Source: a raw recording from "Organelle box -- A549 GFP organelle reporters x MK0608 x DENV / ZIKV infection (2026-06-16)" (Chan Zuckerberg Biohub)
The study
Live A549 human lung adenocarcinoma cells, each well with one GFP organelle marker and one mCherry virus reporter, are filmed with or without dengue or Zika virus, and with the replication inhibitor MK-0608 or its solvent DMSO.

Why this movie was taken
It is one of 16 fields of the Zika virus plus DMSO (vehicle) well with this marker; companion wells are uninfected and/or given 30 uM MK-0608. It was not chosen for what it shows. Top left: GFP-G3BP1, a stress-granule marker (maximum projection, which may not span the whole cell depth). Top right: label-free phase, one plane. Bottom left: mCherry pAL17, a ZIKV translocation sensor; from general knowledge, such sensors are anchored in the endoplasmic reticulum and designed to enter the nucleus when cut by the viral protease. Bottom right: merge, GFP green, mCherry magenta. Spinning-disk confocal, 0.353 µm per pixel, gamma 0.7, fixed contrast; bright parts may saturate. Four frames, at 0, 6, 12 and 18 h after the first; filming began a few hours after virus was added, dose not given. Cells may move, divide or detach unseen between frames. Bleaching, drift and focus are uncorrected.

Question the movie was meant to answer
Do the distributions of G3BP1 and of the virus sensor, or the cells' appearance, change over 18 h in the Zika-infected, vehicle-treated well, and if so when and in which cells?

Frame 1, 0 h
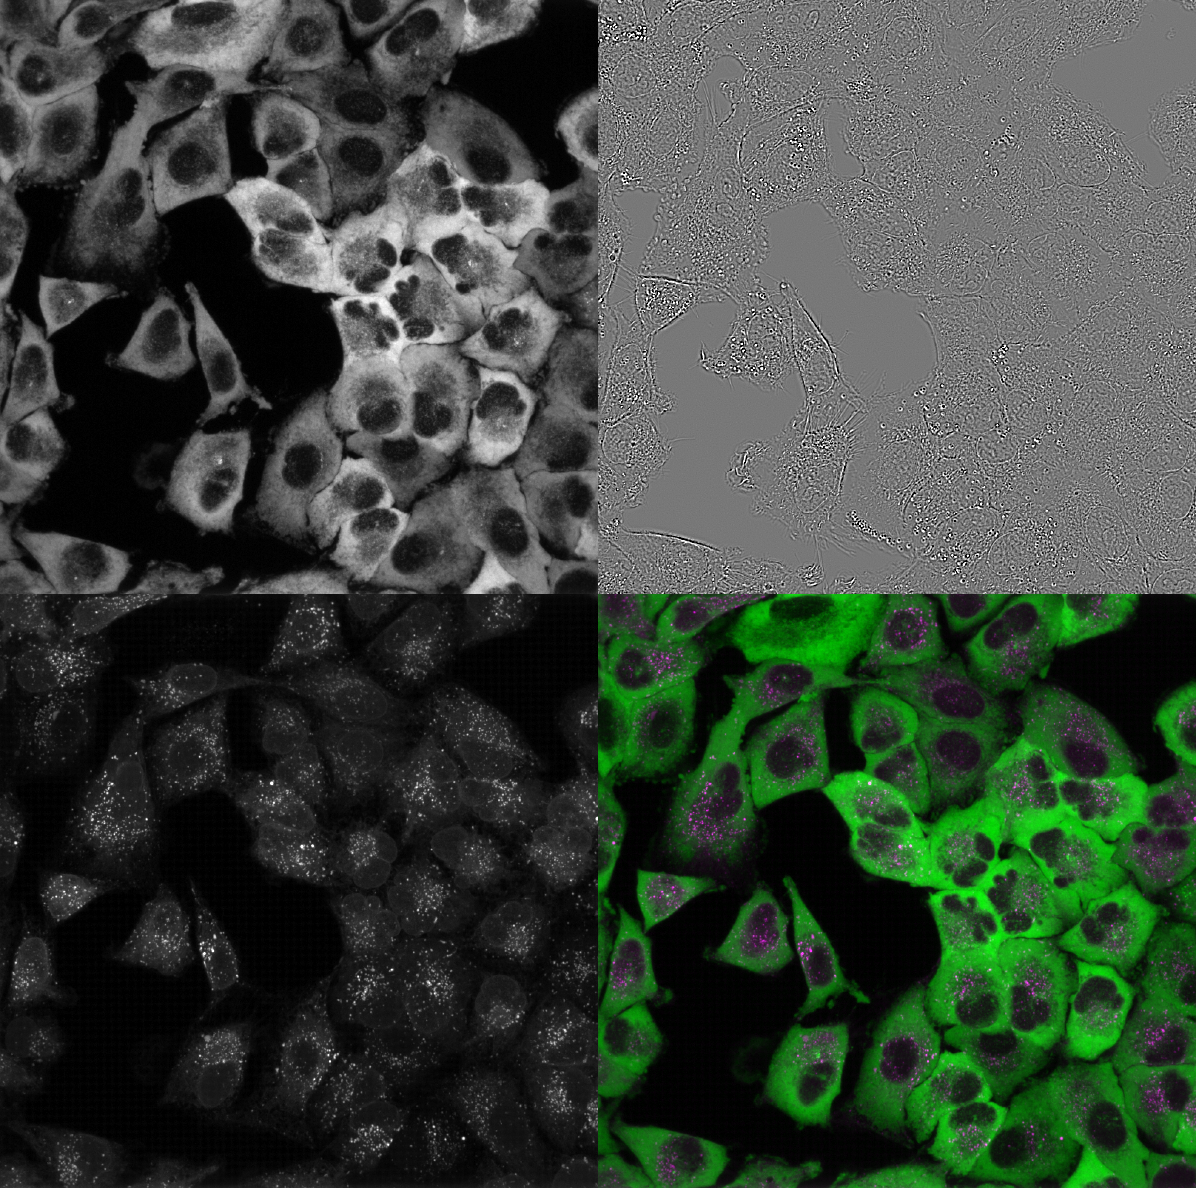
These A549 lung cells carry two reporters that follow opposite sides of an infection. G3BP1 is an RNA-binding protein normally dispersed in the cytosol. When stress stalls translation, it condenses with untranslated mRNA into stress granules, which flaviviruses are known to suppress, partly by taking over G3BP1. Zika RNA is translated at the ER, where the viral NS2B-NS3 protease cuts the polyprotein and should also free the sensor's mCherry to enter nuclei. DMSO leaves replication unblocked, so the movie asks whether, and in which cells, either reporter moves.

At this point the cells show neither response clearly. G3BP1 fills the cytoplasm and is excluded from nuclei, with only an occasional small bright dot rather than many granules; uninfected cells carry such dots too. The sensor outlines some nuclei faintly, as expected for ER and nuclear envelope, and no nucleus is strongly filled; its bright perinuclear puncta are probably lysosomes or aggregates holding mCherry.

One patch of G3BP1-bright cells stands out: their nuclei are lobed and pushed aside by a granular, G3BP1-poorer zone. Flavivirus replication compartments can sit against the nucleus, but uninfected wells contain the same lobed, G3BP1-bright cells at this time. The shape is therefore most likely a pre-existing trait of these cells, perhaps from failed divisions. The attached, spread monolayer shows no widespread cell death.

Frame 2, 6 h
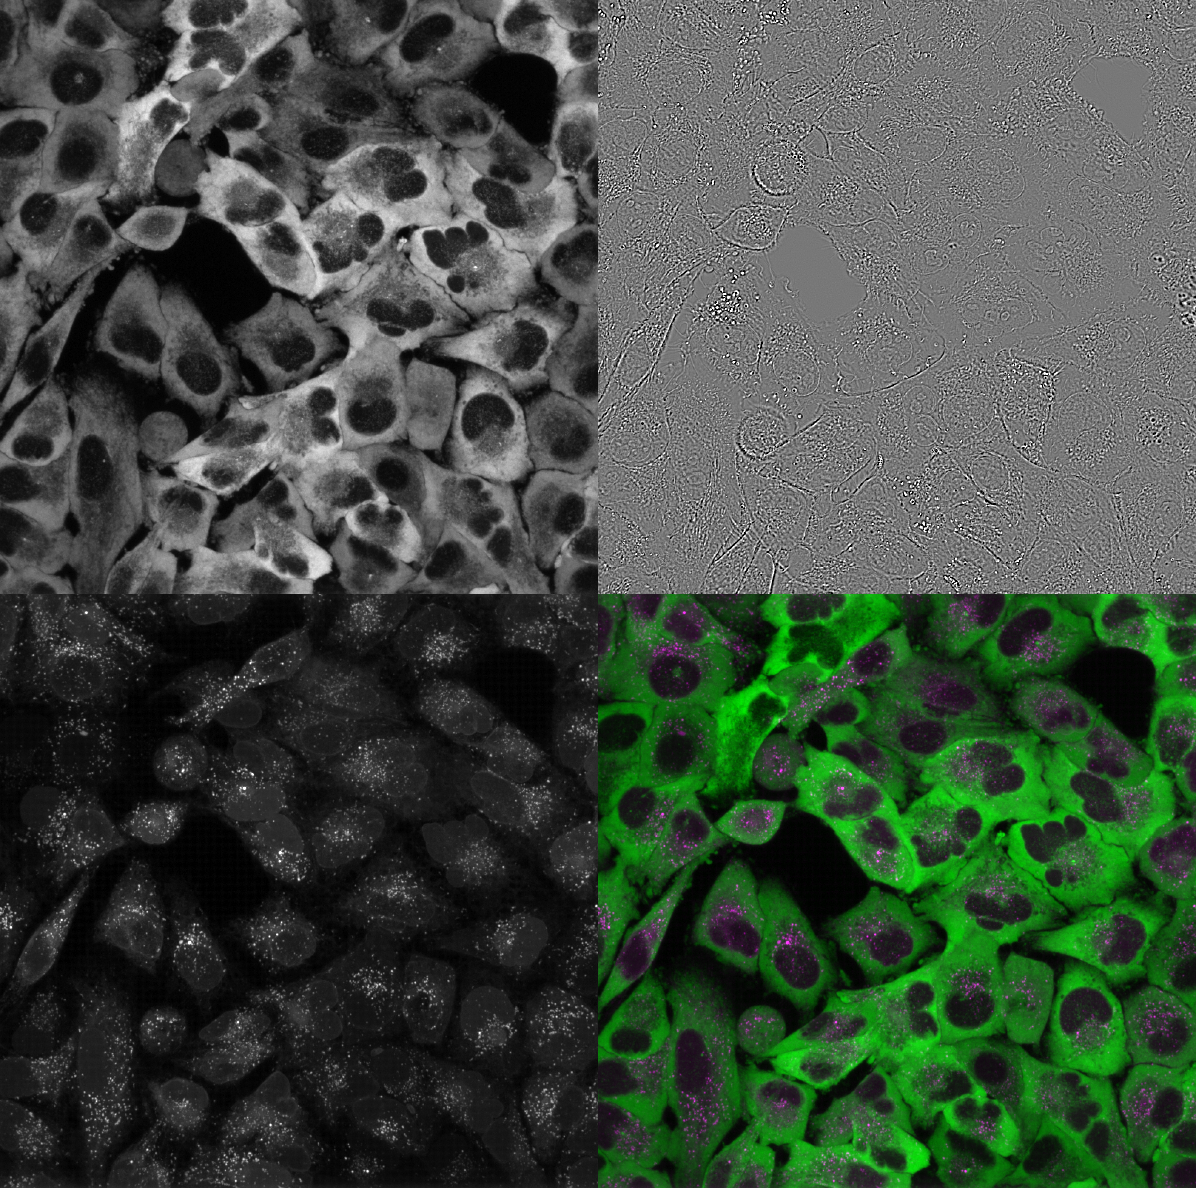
The cells spend this interval spreading and dividing, with no clear stress-granule response. Neighbours have moved into much of the central gap, so the cytoskeleton and adhesions still support migration. Two cells have rounded up and a third has become blocky; in all three G3BP1 runs evenly through the cell with no dark nucleus. Mitosis would explain them, because nuclear envelope breakdown lets a cytosolic protein mix throughout the cell, and in the blocky cell the sensor leaves a small dark core, as around condensed chromosomes. Early death is less likely, since their edges are smooth, but a single time point cannot exclude it.

G3BP1 remains diffuse elsewhere, with only isolated dots. That fits either unstressed cells or viral suppression of granules. The sensor stays mostly in perinuclear puncta and ER. A few nuclei, including those of two adjoining G3BP1-bright cells beside the gap, have lost their bright rim and fill faintly and evenly. This could be the first sensor cleavage, but such nuclei are about as scarce as in uninfected wells, roughly one in eight, so protease activity is not yet shown.

The G3BP1-bright cells keep their granular zones beside deeply lobed nuclei, some with seemingly separate lobes. Uninfected cells have equally lobed nuclei at this time, so this persistence fits a stable cell trait better than a viral effect.

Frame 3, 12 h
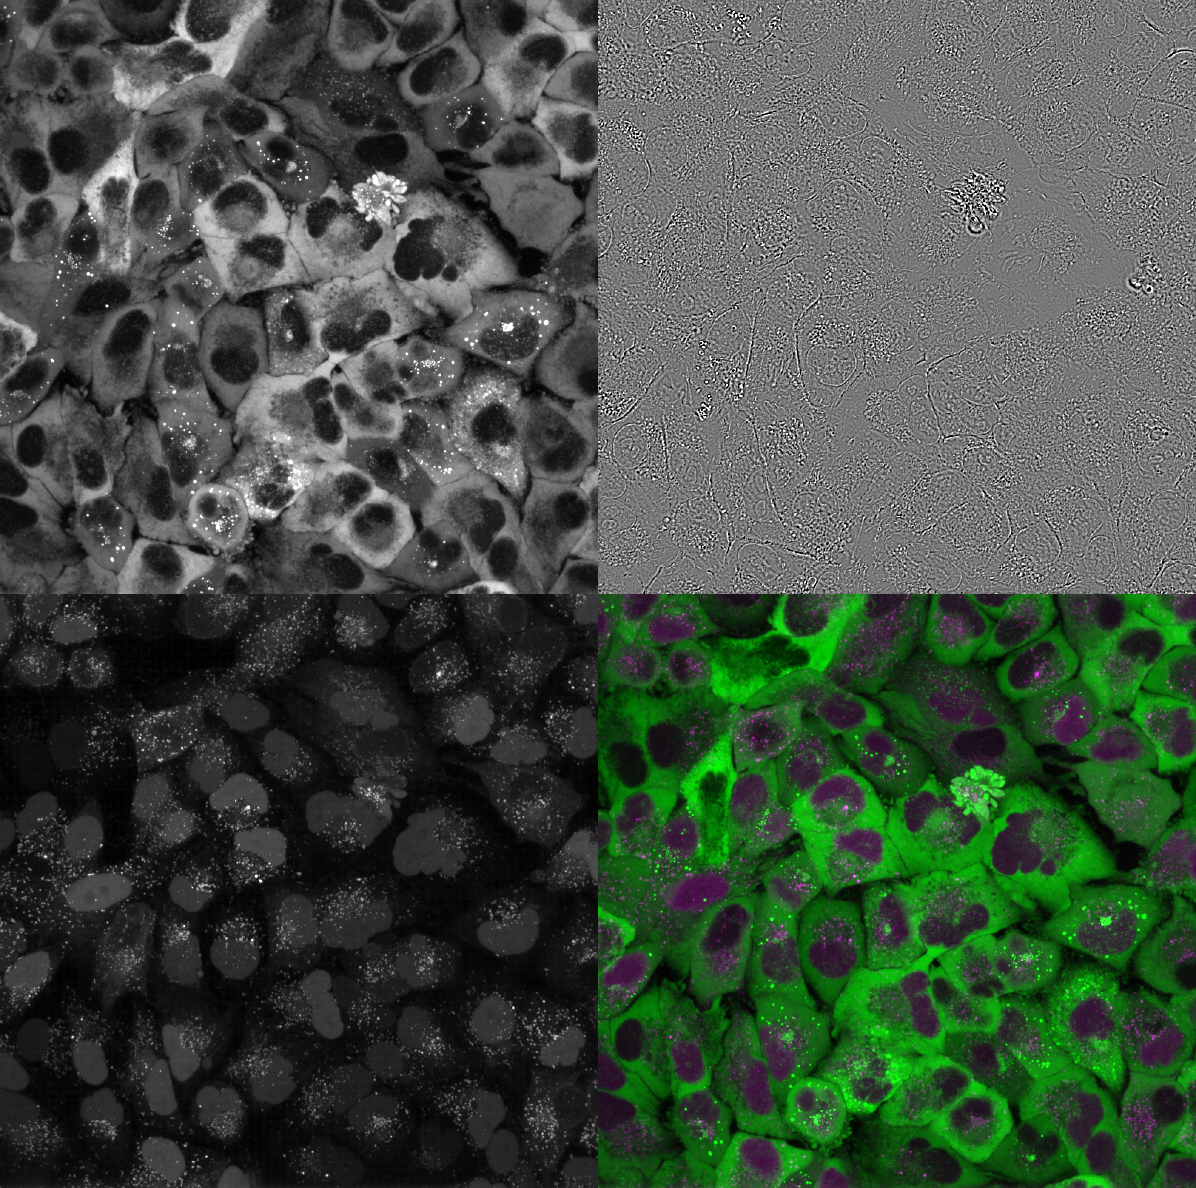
Viral protease has probably become active across much of the monolayer. mCherry now fills many nuclei evenly while its ER haze fades: the share of nuclei at least three times brighter than their cytoplasm rises from about 13% to 57%, and uninfected cells show no such shift. Signal moving from ER to nucleus is what cleavage by Zika NS2B-NS3 should produce. Some nuclei stay dark, so infection or sensor level varies between cells. Lobed nuclei also fill, which favours infection in those cells but does not show that the virus shaped them.

G3BP1 responds in only a subset: round cytoplasmic condensates appear, often with a brighter juxtanuclear clump. Viral double-stranded RNA could activate PKR and stall translation, producing stress granules. RNase L-dependent bodies are at least as likely, because they are smaller and rounder and are what A549 cells with intact RNase L form in response to double-stranded RNA [PMC10830107]. The clump may be G3BP1 gathered near replication sites, where it is found in Zika-infected Huh7 cells [PMC6613768]. In two adjoining filled cells the juxtanuclear zone has rounded into a compact body while G3BP1 elsewhere stays diffuse. Several condensate-bearing cells have filled nuclei, yet many filled cells lack condensates, compatible with viral suppression or different timing.

One cell has collapsed into G3BP1-bright blebs, resembling apoptosis, and phase shows a second blebbed body. Spreading neighbours have closed most of the central gap.

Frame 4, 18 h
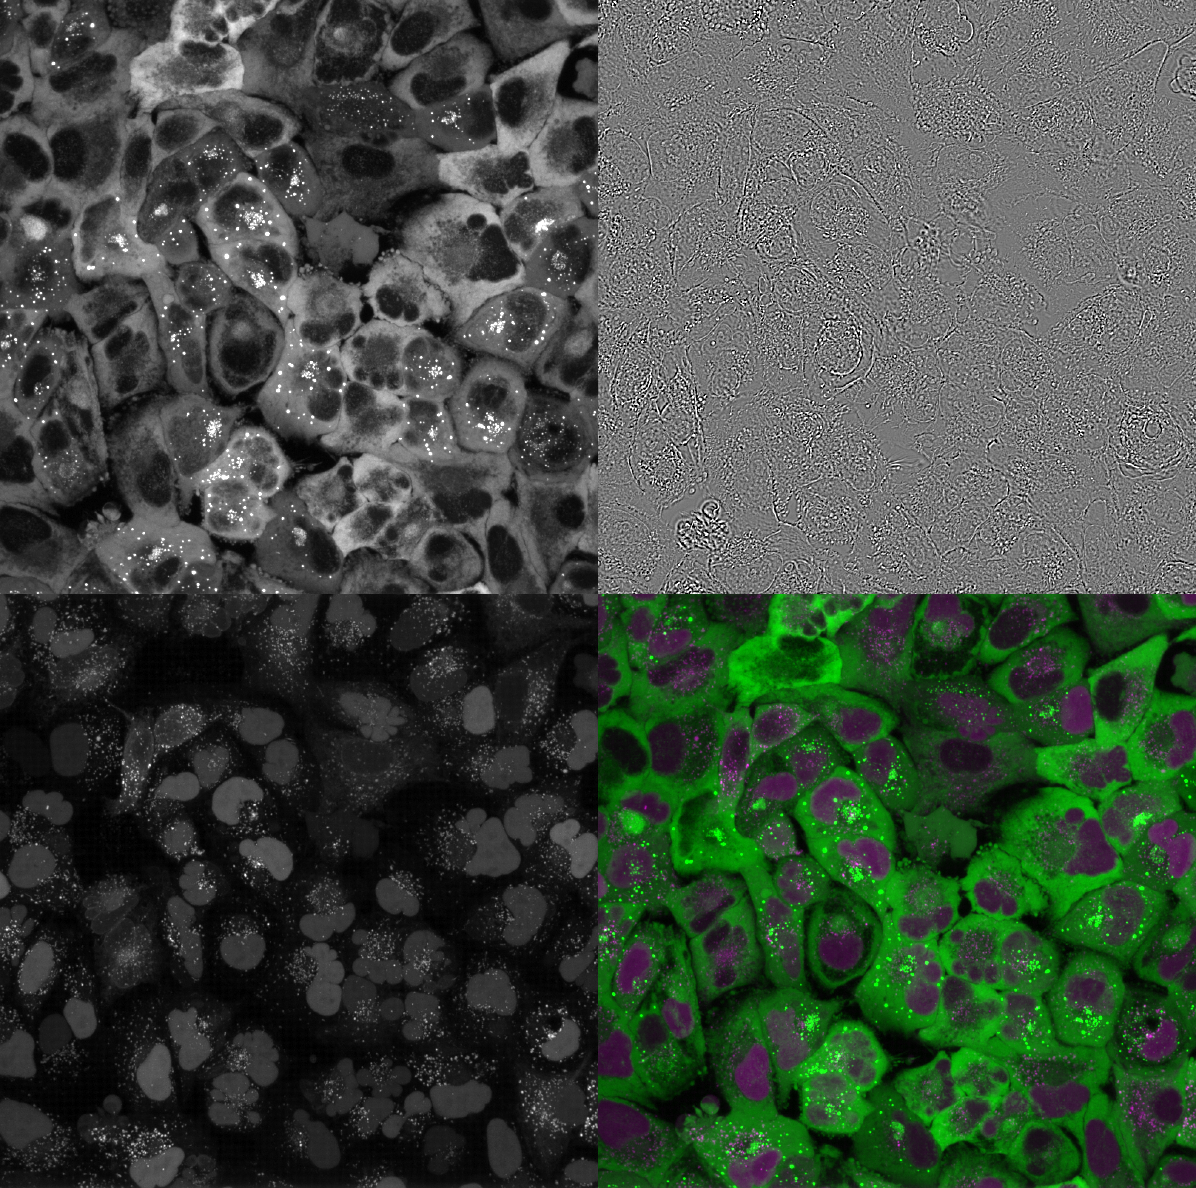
Infection now appears to be producing a broader, more mature G3BP1 response. Cells with several bright condensates rise from about 13 to 23 of roughly 60, and many also have a dense granule cluster beside the nucleus. Two adjoining cells with filled nuclei but no condensates at 12 h now show both, with the clusters where their compact juxtanuclear bodies lay. For them the earlier difference was one of timing, not lasting suppression. Accumulating viral RNA probably activates PKR or RNase L; the clusters could be G3BP1 gathered near replication sites, though no viral marker tests this. Some filled cells still lack condensates.

Nuclear mCherry persists, somewhat brighter in some cells, while the cytoplasmic haze fades further, consistent with continued sensor cleavage; a few nuclei stay dark. Many nuclei are kidney-shaped or multilobed, several curving around a granular or condensate-rich zone. Lobed nuclei are not clearly commoner than at the start or than in uninfected wells, so nuclear shape does not report infection here; replication compartments may have settled into dents that already existed. The bright blebbed cell is no longer where it was, so it has detached or shifted, and another blebbed body lies elsewhere. Death is thus continuing in a few cells, yet most of the monolayer remains attached.

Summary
Zika RNA is translated at the ER, where the viral protease should cut the sensor and let mCherry enter nuclei. G3BP1 meanwhile is a cytosolic RNA-binding protein that condenses when translation stalls. At 0 h neither reporter showed a clear response: G3BP1 was diffuse and the sensor lay in ER and perinuclear puncta; one G3BP1-bright patch had lobed nuclei, as uninfected cells also do. By 6 h cells had spread into the gap and three were probably dividing; a few nuclei held faint, even mCherry, no more often than in uninfected wells. By 12 h more than half the nuclei were filled while the ER haze faded, probably reporting protease activity, and a subset of cells had G3BP1 condensates; one cell had blebbed as in apoptosis, and phase showed a second blebbed body. By 18 h nuclear mCherry persisted and condensates had spread to more cells, often with a dense cluster beside the nucleus. Probably viral RNA sensing by PKR or RNase L drives condensation, but neither was measured. Most of the monolayer stayed attached.

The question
Largely answered for timing. Both distributions change: the sensor shifts clearly into many nuclei between 6 and 12 h (about 13% to 57%, then 64% at 18 h), and G3BP1 condenses in about a fifth of cells by 12 h and two-fifths by 18 h. The two overlap imperfectly, since some filled cells lack condensates and a few nuclei stay dark. Lobed nuclei are equally present at 0 h and in uninfected wells, so they are not a response; death appears limited. Three uninfected fields (two vehicle, one MK-0608) showed no condensate response, and nuclear filling stayed rare in the two measured for it. In one Zika field with MK-0608, filling stayed near baseline until 12 h and reached only a third of nuclei by 18 h, with condensates in a few cells. A second field of the Zika plus DMSO well repeated the changes seen here. This supports infection and replication as causes, but with one well per condition; six-hour gaps blur onset, and condensate identity is untested.

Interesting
First, two adjoining cells had filled nuclei and no condensates at 12 h, then condensates at 18 h. Protease activity may precede G3BP1 condensation, perhaps because RNA sensing needs more viral RNA. Confidence is moderate for this pair and low in general; film every 15 minutes and compare PKR- and RNase L-knockout cells.

Second, some condensate-bearing cells at 12 h look dim in cytosolic G3BP1, but on average they are no dimmer than condensate-free neighbours, so general depletion of the soluble pool is not supported. Expression level may decide which cells look dim. Confidence is moderate; track total GFP per cell, and stain for eIF3 and poly(A) RNA to separate stress granules from RNase L-dependent bodies.

Third, in that pair the zone cupped by each nucleus was a compact, round G3BP1 body at 12 h and held a G3BP1 granule cluster at 18 h. In other human cells Zika builds its replication compartment beside the nucleus, around the centrosome [PMC13517270], so G3BP1 may be gathering there; a centrosomal or Golgi zone present before infection could also explain the position. Confidence is moderate for the sequence and low for the cause; stain dsRNA, NS3 and a centrosome marker.

